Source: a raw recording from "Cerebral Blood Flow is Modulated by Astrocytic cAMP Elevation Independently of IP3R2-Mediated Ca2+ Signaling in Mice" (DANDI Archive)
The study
The authors ask whether a rise in cAMP in astrocytes, which wrap the brain's blood vessels, changes vessel diameter, and whether calcium release through IP3R2 is needed. In test mice, cortical astrocytes express bPAC, an enzyme that makes cAMP under blue light.

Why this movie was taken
It is one of many recordings, from the comparison group for the bPAC mice: an awake male C57BL/6j control, 11 weeks, given 1 s of blue light. Somatosensory cortex is seen from above by one-photon macroscope. Astrocytic Pink Flamindo brightens as cAMP rises; vessels are dark and single cells are not resolved. Left: fluorescence, fixed contrast. Right: smoothed brightness change from the first 18 s (mid-grey none, white brighter, black dimmer; range ±12%). Blue light is on from 18.9 to 19.9 s; the even flash then is light leaking into the camera. The clip covers 0 to 119.2 s in 150 frames, about 0.8 s apart, each averaging four raw frames; it is an excerpt of a longer recording. Scale not recorded. Blood volume, movement and bleaching also alter brightness; motion and bleaching are uncorrected.

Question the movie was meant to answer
In a control mouse, does brightness over the cortex or vessels change around or after the light pulse, and if so where and when?

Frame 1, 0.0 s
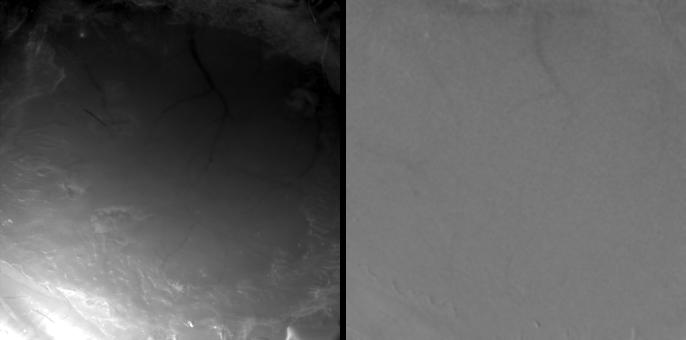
Astrocytes tile this awake mouse's somatosensory cortex and wrap its vessels with their endfeet, so they are well placed to influence smooth muscle tone and blood flow. Their Pink Flamindo brightens when cAMP binds it. Normally cAMP reflects a balance between adenylyl cyclases, driven for example by noradrenaline during arousal, and the phosphodiesterases that degrade it. bPAC would bypass those receptors, but this control presumably lacks it, so the coming pulse tests whether light alone, or its heating, alters cAMP or vessel calibre. Blue light can by itself relax arteriolar smooth muscle in mice without any light-sensitive protein (PMC5290324), so this control matters.

The cortex is now in its resting state before the light. A branching surface vessel stands out because haemoglobin absorbs light; whether it is artery or vein cannot be told from this frame. The tissue between vessels is about 1% dimmer than its 18 s average, and about 2% beside the upper trunk, with no local patch suggesting a cAMP rise. The main vessel trunk and a few finer branches are darker still relative to that tissue, by up to about 0.6%, so surface vessels, and probably capillaries, hold slightly more blood than average. Spontaneous vasomotion or an arousal-linked dilation could do this in an awake animal, though a small brain movement would also leave such lines. Astrocytic cAMP need not have changed.

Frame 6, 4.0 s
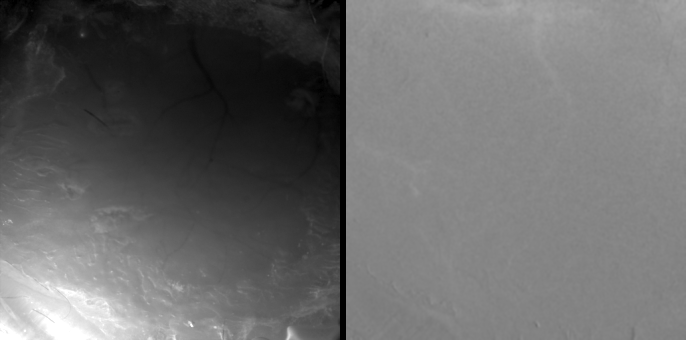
The vessels are losing blood spontaneously, well before any blue light. The main trunk and one of its branches were darkest relative to their average at 0.8 s, faded to neutral by 3.2 s, then turned slightly brighter than average by 4.0 s; a second, finer vessel toward the opposite side reversed with them. Less haemoglobin in the light path lets more fluorescence through, so the arterial tree probably relaxed briefly and its smooth muscle is now regaining tone, though the vessel wall itself is not resolved. The single-sign reversal along the vessels, without paired light and dark edges, makes sideways brain movement less likely than the first note allowed; a focus shift remains possible.

The tissue between vessels brightens faintly and broadly too. Draining capillaries would explain this, whereas a small astrocytic cAMP rise cannot be excluded but would not by itself outline vessels. Such resting swings set the background against which any light response must be judged.

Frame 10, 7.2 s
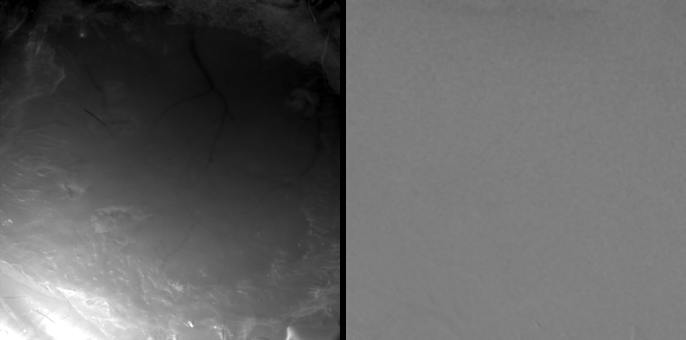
The vessels are returning to their average blood content, ending the low-volume phase, but not all at once. The main trunk stayed brighter than its average through 4.8 and 5.6 s, when a finer branch beside it was also faintly bright. The upper trunk merged with the tissue at 6.4 s, while the trunk near its fork, the side branch and the finer opposite vessel were still faintly bright and faded more slowly, the opposite vessel remaining so at 7.2 s. The tissue dimmed too, most clearly near the upper trunk. Refilling of surface vessels and capillaries would restore haemoglobin absorption in this way, probably as smooth muscle relaxed again.

For the upper trunk and the tissue, most of the reversal took only about 0.8 s, quick for slow vasomotion, and the brightness gradient toward the margin changed with it, so movement or a focus shift may add to this step. The slower return of the other branches is harder to explain that way and favours blood volume. Loss of cAMP across the cortex in 0.8 s is an unlikely main cause. No blue light has been given, so this remains baseline variability.

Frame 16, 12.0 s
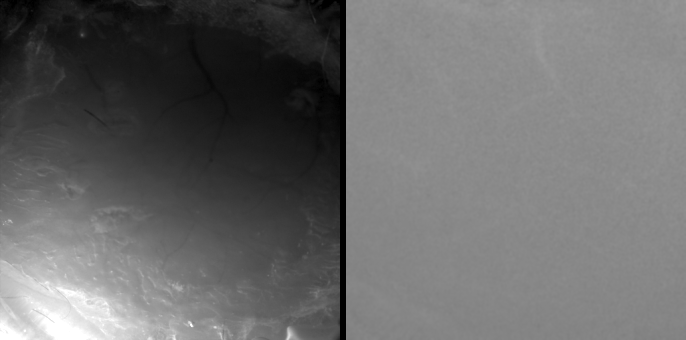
The vessels have gone through a second spontaneous swing in blood content, filling and then emptying. The main trunk, which was neutral at 7.2 s, turned darker than its average at 8.0 and 8.8 s, faded by 9.6 to 10.4 s, then became brighter at 11.2 and 12.0 s, with its side branch now faintly bright too. A finer vessel on the opposite side followed the same order, and the tissue between them dimmed and brightened broadly in step.

Dark phases about 7 to 8 s apart give a rhythm near 0.13 Hz, close to the roughly 0.1 Hz vasomotion known from awake mouse pial arterioles, in which smooth muscle tone rises and falls. This makes vasomotion more likely than the last note allowed, and suggests, without proving, that the trunk is an artery. Two cycles are few, and rhythmic movement or focus shifts could still contribute. Nothing here requires an astrocytic cAMP change, and the light is still about 7 s away.

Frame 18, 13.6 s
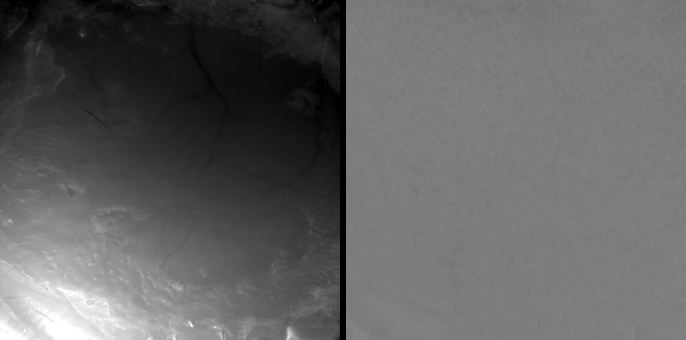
The vessels are refilling again, closing the low-volume phase of the second swing. The main trunk, brighter than its average at 12.0 s, had almost merged with the tissue by 12.8 s and has no clear outline at 13.6 s, so its blood content is probably back near average. The cortex between vessels dimmed in the same two steps, to about its average or slightly below, as expected if capillaries and small surface vessels also regained haemoglobin. A few very faint dark traces now appear away from the trunk, but they are too weak to say that finer vessels fill first.

This return comes about 6 to 7 s after the previous one, which fits the rhythm suggested earlier, and smooth muscle relaxing in a vasomotion cycle remains the likeliest driver. The broad dimming could also include a focus shift, and a small astrocytic cAMP fall cannot be separated from it. Because this precedes the light, similar swings afterwards would not by themselves indicate a response.

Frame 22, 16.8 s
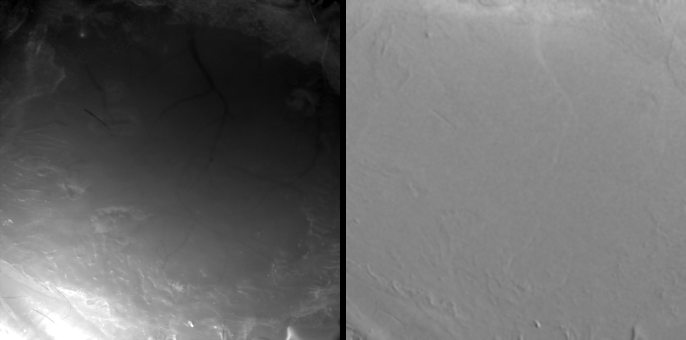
The awake mouse probably moved just before the light, shifting its brain slightly sideways under the microscope while the vessels began to empty. By 16.8 s relief-like paired light and dark edges outline fixed features at the window margin, and a thin strand that looks like surface debris shows the same pairing, as sideways displacement would produce. The shift is only a few per cent of the trunk's width, enough for roughly a fifth of the trunk's brighter trace. The trunk brightens with one sign and no dark partner, so loss of blood is the better explanation for most of it.

Before this, the trunk filled slightly, turning faintly darker at 14.4 and 15.2 s, then merged with the tissue at 16.0 s. That is 6 to 7 s after the previous filling, which keeps vasomotion plausible, though this phase was weaker. The cortex also brightened broadly, most near the margin beyond the trunk's upper end; displacement under uneven illumination could do this, so it is poor evidence for a cAMP rise.

In other awake mice, blood volume in pial arteries peaks about 3 s after running begins (PMC11931294), so an arousal response could overlap any response to the pulse about 2 s away.

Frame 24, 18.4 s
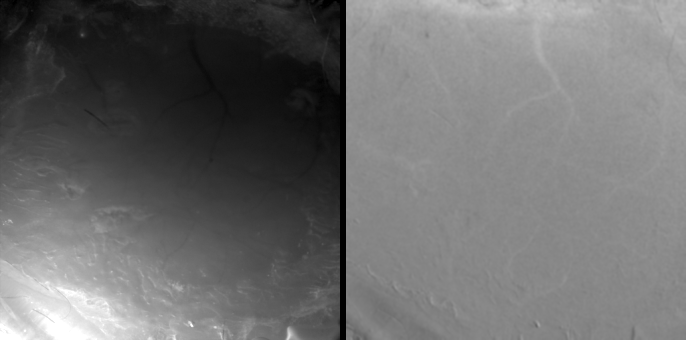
The vessels are losing blood again, in a third low-volume phase that is strongest just before the light. The main trunk brightens strongly by 17.6 s and stays bright at 18.4 s, about 1% above the tissue beside it. Its side branch and downstream limb, the finer vessel on the opposite side, a curved vessel near the window edge and vessels lower in the cortex join in, so nearly the whole visible tree empties together.

The vessel traces hold at 18.4 s while the debris strand's paired edges and the margin relief weaken. The trunk's dark profile has also become about 15% shallower and slightly narrower than at its fullest in the baseline, whereas blur would have widened it. Low-volume phases near 4 to 5, 11 to 12 and now 17.6 to 18.4 s recur about every 6 to 7 s, favouring vasomotion, with smooth muscle probably regaining tone. Noradrenaline-driven constriction after movement is a possible contributor.

The broad tissue brightening fits capillary draining or residual movement as readily as cAMP. No flash has appeared yet, so the pulse will meet vessels likely to refill within seconds anyway.

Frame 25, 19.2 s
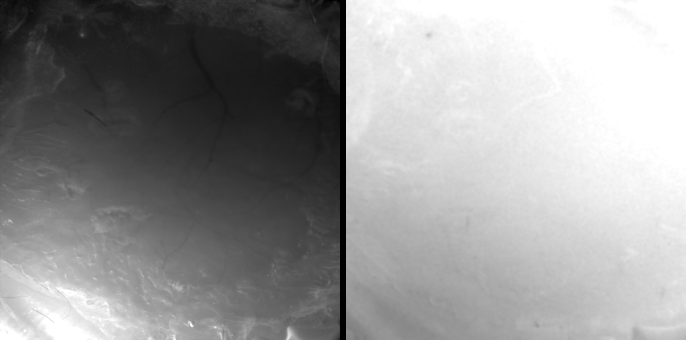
The blue light has reached the cortex, and this frame cannot show whether the astrocytes or vessels respond. Nearly the whole field brightens within one 0.8 s step, saturating where baseline fluorescence is lowest and changing least at the bright window margin. Leaked light adding a similar amount everywhere would produce that pattern. An astrocytic cAMP rise would instead scale with the indicator's own fluorescence, and need not reach the margin, so it is a poor explanation for the flash, although a smaller rise could lie beneath it.

The main trunk and side branch still show faint bright traces, but this no longer reliably means low blood content, because the same added light is a larger fraction of a dark vessel's signal. The downstream limb and lower vessels look crisper in the raw view. They may be refilling, or the brain may have settled back into focus, or haemoglobin may be absorbing the reflected blue light. Vessel calibre and cAMP can only be judged once the pulse ends.

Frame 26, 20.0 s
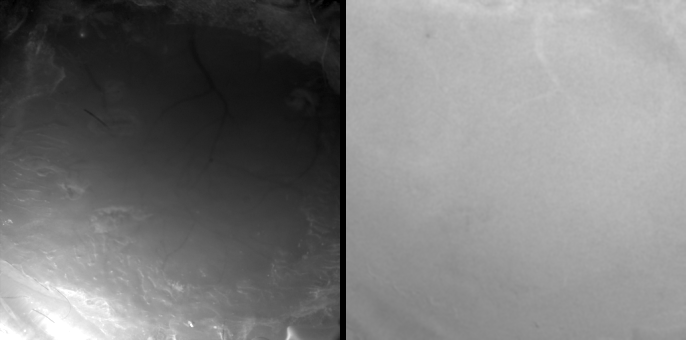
The vessels are probably already refilling as the pulse ends, with no sign yet of dilation beyond their resting state. The upper trunk still stands out as a brighter-than-average band down to its fork, with the side branch faintly bright, but leaked light falls equally on vessel and tissue, raises a dark vessel's relative trace and accounts for about half of the trunk's. In the raw view the trunk and side branch have regained roughly half of the darkness they had lost by 18.4 s, and the downstream limb most of it. Smooth muscle is probably relaxing out of the low-volume phase that began before the light. The return is due on the earlier 6 to 7 s rhythm, so it need not be a response to the pulse.

The cortex loses most of its added brightness within one 0.8 s step, as leaked light should when switched off and faster than astrocytes would be expected to clear cAMP. It remains several per cent above baseline across the cortex, including parts of the window margin. Four raw frames are averaged, so the last of the pulse is probably included, and the pre-light brightening from low blood volume or movement may persist. A small cAMP rise cannot be excluded, but the following seconds, free of blue light, are needed to test it.

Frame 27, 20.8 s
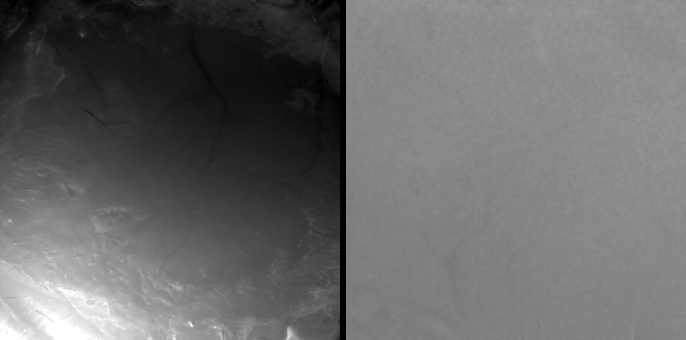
The vessels appear to be refilling now that the blue light is off, with those lower in the cortex ahead of the main trunk. Two fine, branching lower vessels turn faintly darker than their average, so they probably hold slightly more blood. The trunk loses its bright trace except near its upper end, and its side branch merges with the tissue. Low-volume phases have recurred about every 6 to 7 s, so this return was due without any light. Smooth muscle relaxing in a vasomotion cycle remains the likeliest cause, although heating by the pulse or a focus shift cannot be excluded.

The tissue between vessels falls almost uniformly to just above its pre-light average, with no local patch. Most of the excess at 20.0 s was therefore probably leaked light, which may also have exaggerated the trunk's low-volume trace then. Astrocytes show no clear cAMP rise about 1 s after the pulse, but a slower one could still develop.

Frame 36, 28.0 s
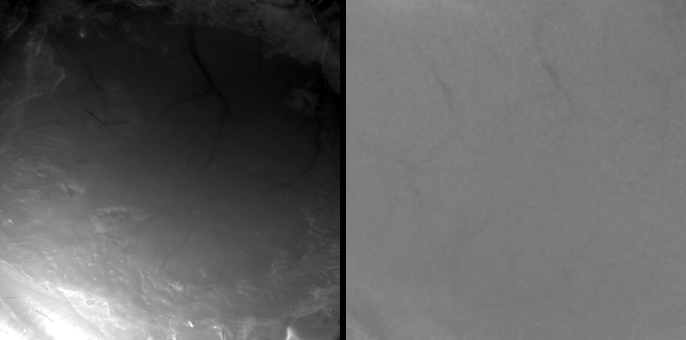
The vessels are taking up blood after the light, starting away from the upper trunk and then in repeated short surges. The finer vessel opposite the trunk darkens at 22.4 s, while the upper trunk is neutral; by 24.0 s most vessels are close to neutral, the opposite one still slightly dark. The trunk, its side branch and that opposite vessel then fill clearly at 25.6 s, lose most of the gain by 27.2 s and fill again at 28.0 s, when the curved vessel near the window edge also darkens faintly. The debris strand shows no matching dark trace, which favours haemoglobin over a focus change.

The two clear fillings are only about 2.4 s apart, so the regular 6 to 7 s rhythm proposed earlier now looks too simple. The upper trunk is no fuller than it was before the light, but the trunk near its fork and the opposite vessel are darker than at any time in the baseline, the latter about twice as dark. Smooth muscle tone probably fluctuates irregularly, perhaps with arousal. Blue light can relax arteriolar muscle directly in mice lacking light-sensitive proteins (PMC5290324), so a light effect is possible, but one trial cannot establish it.

The cortex stays about 0.2 to 1% above its average for most of the interval and dims slightly below it at 28.0 s, all within its earlier swings. Astrocytes show no clear cAMP rise within 8 s of the pulse, although added haemoglobin could mask a small one.

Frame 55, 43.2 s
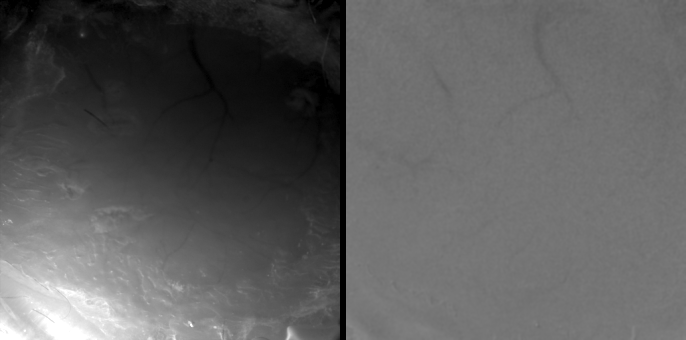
The vessels stay fuller than their pre-light average in every frame viewed, about 10 to 23 s after the pulse, so the last note's picture of surges without sustained filling now looks incomplete. The trunk and the finer vessel opposite remain dark, weaken at 35.2 s, then strengthen by 38.4 s. A branching vessel lower in the cortex is clear at 40.8 s, and the trunk's side branch at 43.2 s. Smooth muscle has probably relaxed to a lower average tone, with vasomotion superimposed.

Uniform bleaching would not darken vessels more than neighbouring tissue, and the debris strand leaves no matching trace, so added haemoglobin fits best. The fixed features of the window stay in place, with only faint relief at one corner near 40.8 s, so no brain movement accompanies this filling; arousal without movement remains possible. A delayed effect of light or heating is also possible, but one recording cannot establish it.

The cortex dims gradually and broadly, as bleaching and capillary filling would produce. Astrocytes show no evident cAMP rise, although a small one could be hidden and a fall cannot be excluded.

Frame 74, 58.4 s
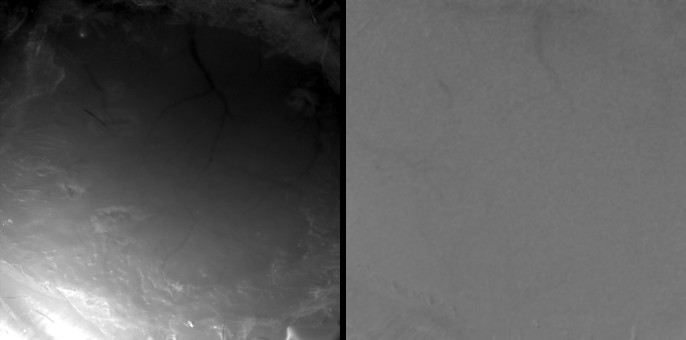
The vessels empty back to about their pre-light blood content and then refill, so the raised filling after the light is not a steady plateau, as the last note might suggest. The side branch fades by 45.6 to 46.4 s, the trunk weakens by 48.0 s, and by 51.2 s nearly all vessel traces are gone, although the finer opposite vessel stays faintly dark. The trunk, side branch and opposite vessel are dark again by 52.8 to 53.6 s, then are weaker by 58.4 s as a branching lower vessel becomes clearer. Smooth muscle probably regained tone briefly and then relaxed again.

A disturbance at 47.2 to 48.8 s is confined to bright material at one corner of the window margin. The rest of the margin and the debris strand stay in place, so the brain did not shift as it did before the light, and this emptying gives no support for movement-linked constriction.

The cortex brightens at 51.2 s and dims by 53.6 s along with the vessels, which fits capillary draining and refilling better than cAMP rising and clearing. Bleaching alone would not reverse like this. Astrocytes show no local or sustained brightening about 38 s after the pulse.

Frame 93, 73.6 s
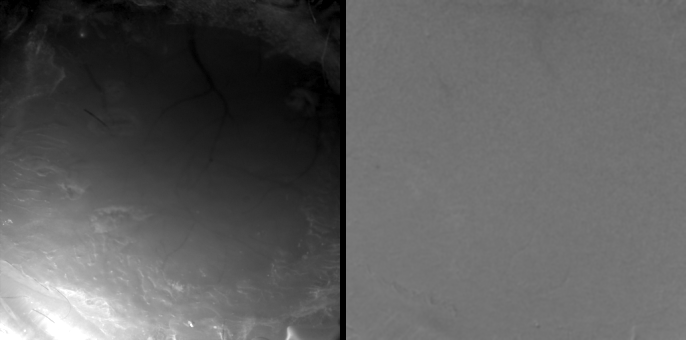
The vessels empty to near their pre-light blood content, then refill and drain repeatedly, each filling about as strong as the last. The trunk, its side branch and the finer opposite vessel lose their dark traces by 60.8 s, are dark again at 63.2 s, weaken through 64.0 to 67.2 s with a brief return at 65.6 s, fill again at 68.8 s and once more at 72.0 s. By 73.6 s only faint traces of the trunk and opposite vessel remain, so this is the draining side of another swing rather than a settled return of smooth muscle tone.

The fixed features of the window margin stay in place throughout, so vessels can empty and refill without visible brain movement, although a brief movement between frames could be missed.

The cortex brightens at 60.8 s and dims by 63.2 s in step with the vessels, again favouring blood volume over cAMP. At 73.6 s it stays dimmer than at 60.8 s although the surface vessels have largely emptied; bleaching or fuller capillaries could explain this. Astrocytes show no local or sustained brightening about 54 s after the pulse.

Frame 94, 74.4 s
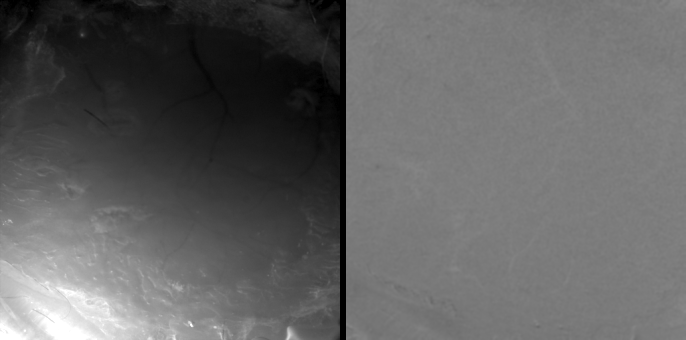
The vessels drop abruptly below their pre-light blood content, more clearly than at any time since the pulse. Within 0.8 s the faint dark trace of the trunk is replaced by a faint bright one, which continues into the side branch and downstream limb. A branching lower vessel also turns bright, while the finer opposite vessel only fades to neutral. Smooth muscle has probably contracted across much of this tree, about 54 s after the light and too late to tie to it.

The cortex rises in the same step from below its average to about that level. Capillary draining fits, and this reversal means bleaching explains less of the dimming at 73.6 s than the last note allowed. The debris strand shows no paired edges and the fixed features have not moved measurably, so displacement is not needed to explain the vessel traces. Astrocytic cAMP would be unlikely to rise this fast and evenly, and no local patch suggests it.

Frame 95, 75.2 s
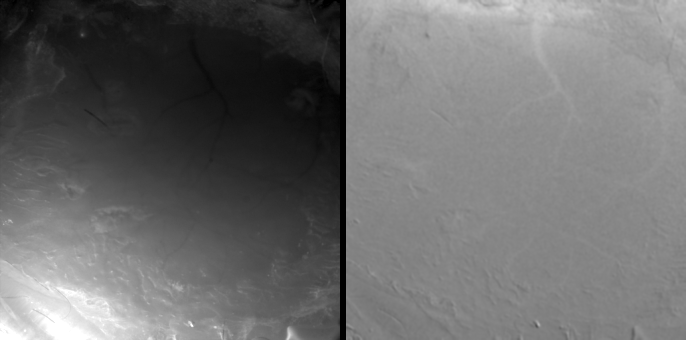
The awake mouse has probably moved, shifting its brain under the microscope much as it did just before the light, while the vessels empty further. Within 0.8 s relief-like light and dark edges appear around the window margin, and the bloodless debris strand shows the same paired edges. The shift is only a few per cent of the trunk's width, enough for about a seventh of the trunk's bright trace. That trace was already present a frame earlier, before the displacement, so most of the emptying is probably real.

The trunk, side branch and downstream limb brighten further, the finer opposite vessel turns faintly bright and so does the curved vessel near the window edge. Noradrenaline released with movement could constrict arterioles, but that is a guess here, and the first drop preceding the visible shift leaves the order of cause and effect open. In other mice, large draining and meningeal veins lose blood as running starts (PMC11931294), which is another possibility while this trunk is not identified as artery or vein.

The cortex brightens broadly, most beyond the trunk's upper end and into the margin, where there is little reason to expect an astrocytic signal. Shifted illumination explains this gradient better than a cAMP rise, and 55 s after the pulse it is poor evidence of a light response.

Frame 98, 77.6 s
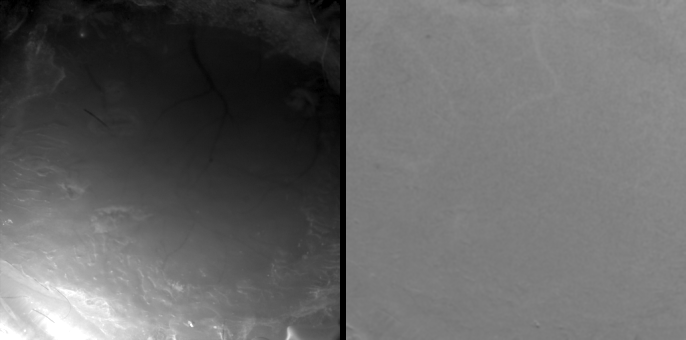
The brain has probably settled back into place, and the vessels still hold slightly less blood than before the light. The margin relief weakens unevenly through 76.0 and 76.8 s and is nearly gone by 77.6 s, as is the debris strand's trace. Even so, the trunk down to its fork and the side branch remain faintly bright, and the finer opposite vessel joins them again. These traces outlast the displacement, which supports real emptying, and smooth muscle has probably regained some tone across these branches. Their traces flickered during the movement, so the order in which they emptied cannot be read.

The cortex falls from clearly above its average to about that level while these vessels stay bright, so most of its excess probably came from displacement rather than drained capillaries. Loss within 2.4 s, shared with the margin, also argues against an astrocytic cAMP rise.

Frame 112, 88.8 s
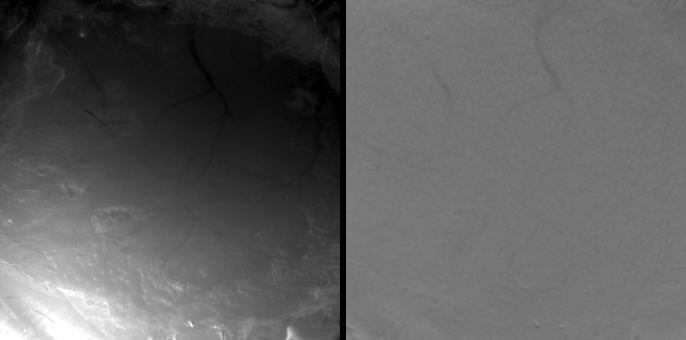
The vessels refill to above their pre-light blood content, in an uneven climb that reaches the upper trunk last. By 79.2 s the trunk is faintly dark and the cortex dimmer, so the emptying at 77.6 s was brief. The finer opposite vessel stays dark from 80.0 s and the trunk near its fork is clearly dark by 83.2 s, while the upper trunk remains near neutral until about 87 s. At 81.6 s the trunk's upper end and nearby tissue brighten briefly into the margin, without relief. The vessels ease at 86.4 s, then all fill, most clearly at 88.8 s, when the start of the downstream limb and a lower vessel join faintly. The debris strand has no matching trace, so added haemoglobin, probably from smooth muscle relaxing, fits best. Local differences in tone, or a mixture of arteries and veins, could explain the staggered filling.

This filling peaks about 14 s after the movement. In other awake mice, arterial blood volume peaks about 3 s after running starts (PMC11931294), so a direct response to this movement is doubtful, though a longer change in arousal could contribute.

The cortex dims broadly at 88.8 s as the vessels fill; astrocytes show no local or sustained brightening.

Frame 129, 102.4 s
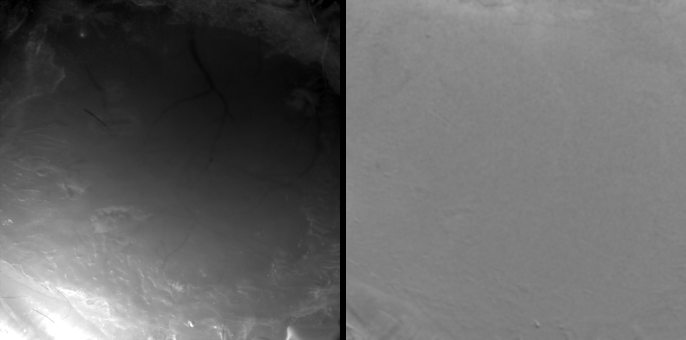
The vessels stay fuller than before the light for about another 12 s, with repeated swings, then empty within about 1.6 s. The trunk weakens at 91.2 to 92.0 s, darkens at 93.6 s, weakens at 94.4 to 95.2 s and is dark again from 96.8 to 100.8 s, strongest at 98.4 s, so smooth muscle tone probably keeps fluctuating around a relaxed level. The finer opposite vessel follows and stays dark to 101.6 s, when the trunk has already begun to fade, so the branches do not empty in unison.

By 102.4 s the trunk and side branch have merged with the tissue or turned slightly brighter. The emptying begins at 101.6 s, before clear margin relief. The debris strand shows only faint paired edges at 102.4 s, and the measured shift is far smaller than at 16.8 and 75.2 s, so movement is slight and most of the emptying is probably real. The cortex brightens broadly, most beyond the trunk's upper end and into the margin, as at 75.2 s but more weakly. About 82 s after the pulse, blood loss and uneven illumination explain this better than an astrocytic cAMP rise; the astrocytes show no separate local brightening.

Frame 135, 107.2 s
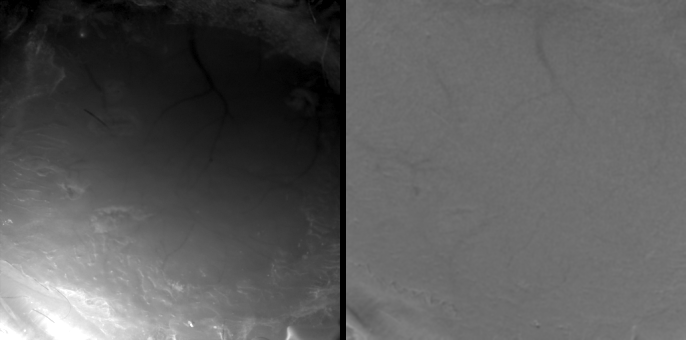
The vessels stay near their pre-light blood content for several seconds and then refill abruptly across much of the cortex. The trunk is neutral at 103.2 s, faintly dark mainly toward its upper end at 104.0 to 104.8 s, neutral again at 105.6 s and faintly dark at 106.4 s. At 107.2 s the trunk, side branch, start of the downstream limb, finer opposite vessel and branching lower vessels all darken, while the debris strand does not. Added haemoglobin fits best, probably from smooth muscle relaxing.

Relief at one corner of the margin, strongest near 104.8 s, persists through 106.4 s and weakens as the vessels fill. It stays confined to that corner while the other fixed features hold still, so the cortex itself has not shifted and settling of the brain is unlikely to create this step. A whole-tree change within 0.8 s is quick, but it resembles the earlier abrupt swings, including those before the light. Arousal could drive it, but no movement clearly marks when that would have begun.

The cortex dims in the same step, as fuller capillaries would produce. Astrocytes show no local brightening about 87 s after the pulse.

